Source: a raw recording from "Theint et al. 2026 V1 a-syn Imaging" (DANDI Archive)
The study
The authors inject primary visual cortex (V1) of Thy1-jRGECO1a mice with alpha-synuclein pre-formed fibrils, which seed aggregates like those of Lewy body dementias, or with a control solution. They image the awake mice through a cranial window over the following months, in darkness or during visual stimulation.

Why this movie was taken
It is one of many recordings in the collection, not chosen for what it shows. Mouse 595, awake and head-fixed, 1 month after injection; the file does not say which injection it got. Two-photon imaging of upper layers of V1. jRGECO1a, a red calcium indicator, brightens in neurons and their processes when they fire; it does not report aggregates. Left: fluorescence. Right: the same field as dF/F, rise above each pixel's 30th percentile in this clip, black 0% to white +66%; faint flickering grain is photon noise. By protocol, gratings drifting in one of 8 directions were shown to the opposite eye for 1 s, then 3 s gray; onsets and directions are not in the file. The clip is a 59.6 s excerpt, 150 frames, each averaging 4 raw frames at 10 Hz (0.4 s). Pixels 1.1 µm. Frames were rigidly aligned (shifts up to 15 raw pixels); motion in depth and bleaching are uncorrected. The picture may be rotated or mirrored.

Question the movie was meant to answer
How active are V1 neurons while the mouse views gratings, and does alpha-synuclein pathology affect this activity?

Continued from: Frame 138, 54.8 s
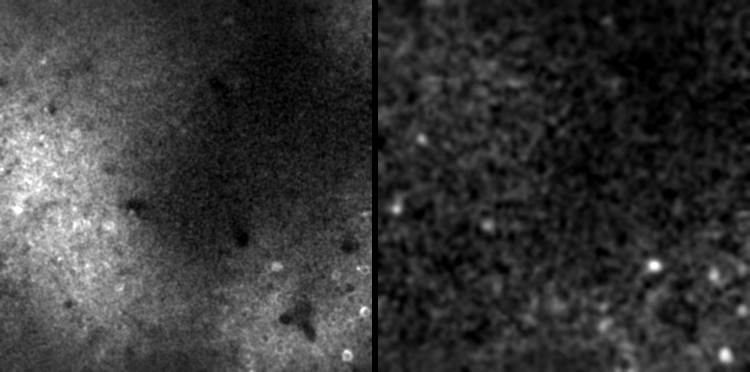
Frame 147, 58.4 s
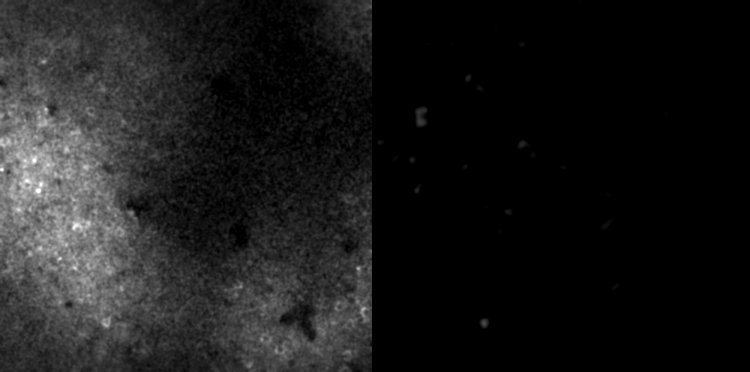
The neuropil rise peaks at 55.2 s, 14% above baseline, fades by 56.0 s and gives way to local firing, before the whole patch drops. At 55.2 s the corner ring stays bright and two other neurons lead, one near the small gap bordering the dim centre; the other strengthens at 55.6 s and is gone by 56.0 s. The compact neuron between the vessels vanishes within 0.4 s, as a single short burst would.

The neuropil peak comes early for the 4 s cycle, but two timed cells still fire near 56 s. The compact corner cell is active from 55.6 to 56.8 s and the cell beside the branched vessel from 56.0 to 56.4 s. The former halves by 57.2 s, when its spiking has probably stopped. At 57.6 s, cells in the edge group and at the dim centre's border fire while the opposite half stays low, favouring local, perhaps shared, input. At 58.0 s two touching ring-shaped cells beyond the edge group become the brightest in the patch, firing together as the general neuropil returns to baseline.

Now only weak traces remain and the patch is 14% below baseline. Rings and vessel gaps are still in place, so this resembles the earlier lows. It probably reflects quieter neuropil more than a loss of focus.

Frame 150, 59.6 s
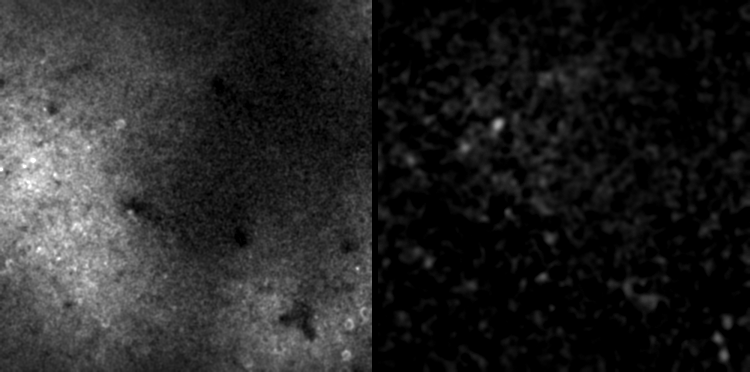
The patch stays 14-17% below baseline for about 0.8 s, the deepest low of the clip, then returns to baseline within one frame as the clip ends. One ring-shaped cell, among the weak traces at 58.4 s, disappears at 58.8 s, returns at 59.2 s and is weak again now. The indicator halves in well under 0.4 s, so two separate brief bursts would produce this alternation; moving in and out of focus is possible but is not shown by its surroundings.

Now neuropil brightens mainly between the edge group and the dim centre. There a neuron with no signal one frame earlier becomes brightest, with a weaker neighbour, and ring-shaped cells in the corner near the branched vessel also rise. Spiking through shared input would fit. This is close to 60.0 s, where the 4 s cycle predicts a rise, yet the clip stops before any peak. Neuropil and at least two cells have followed that cycle through most of the minute, so grating drive is the likeliest reading even without stimulus times. With the injection unknown, no effect of alpha-synuclein can be established.

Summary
Upper-layer V1 neurons receive shared input through dense neuropil, and spiking admits calcium that brightens jRGECO1a, whose signal in Thy1 mice halves in about 110-180 ms [PMC6181368]. Here, activity passed among small, changing groups. Two cells led at 0.0 s, about seven scattered cells were active at 22.8 s, and local groups fired at 28.8, 45.6, 52.8 and 58.0 s. Neighbouring neurons often fired at different times. At 50.0-50.8 s two adjacent rings faded while in focus, slowly then sharply, as expected when firing continues and then stops.

Over these single cells ran a field-wide rhythm. Neuropil rose near 4.4, 8.0, 16.4, 20.0-20.8, 24.4, 28.0 (strongest, 26%), 32.0, 36.4, 40.0 and 52.0 s, with rises off the beat at 46.8 and 55.2 s and little near 12, 44 and 48 s. The brightness averaged about 8% more in the 1.2 s after each multiple of 4 s than in the next 1.2 s, and was higher in 12 of 15 cycles. Lows followed, deepest at 33.2, 53.2-54.0 and 58.4-59.2 s. Rings and vessel gaps kept their form through them. Fast brain motion smeared cells only at 29.2 and 30.4-31.6 s. The clip ended with a return to baseline at 59.6 s.

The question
The movie partly answers how active these neurons are: firing is sparse and shifting, with usually fewer than ten cells standing out in a frame. It gives no reliable spike rate, because frames last 0.4 s and small depth shifts remain uncorrected.

Grating drive is well supported, though onsets are not recorded. The field repeats at 4.0 s, the protocol's period, and at no other period tested between 2.4 and 6 s. The same period appears in another mouse viewing gratings and in this mouse at 3 months, but not in this mouse facing a black screen at 2 months. Single cells lock too. Stimulus-linked movement could contribute, but structure is steady outside 29.2-31.6 s. In other recordings, V1 neuropil responds to gratings more reliably than single cells [PMC5519560]. The movie does not answer whether alpha-synuclein alters activity: the injection is unknown, aggregates are unlabelled, and no animal of known treatment is available.

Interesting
1. One compact corner cell was active in 13 of 15 cycles, usually peaking 0.4-1.2 s after a multiple of 4 s. Answering nearly every grating, it would be broadly tuned. Being small, it may be an apical dendrite cut across. The timing is nearly certain, identity and tuning are guesses. A z-stack and stimulus times would test both.

2. Cells divide by phase. The corner cell and the cell beside the branched vessel fire with the neuropil rise, whereas two cells by the border near that vessel fire mainly 1-3.6 s later (6.4, 7.6, 10.0, 10.4, 17.6 s). The later ones may be suppressed by gratings or respond to their end. The phase difference is fairly certain, the cause a guess. Longer recordings with stimulus times, comparing grating and gray, would test it.

3. Neuropil falls very fast after rises, by 20% of baseline in one frame at 53.2 s. Synchronous input ending, aided by the fast indicator, is likely, and a depth shift or blood-volume change could add. The sequence is clear, its cause is not. A calcium-insensitive second fluorophore with running and pupil records would separate these.

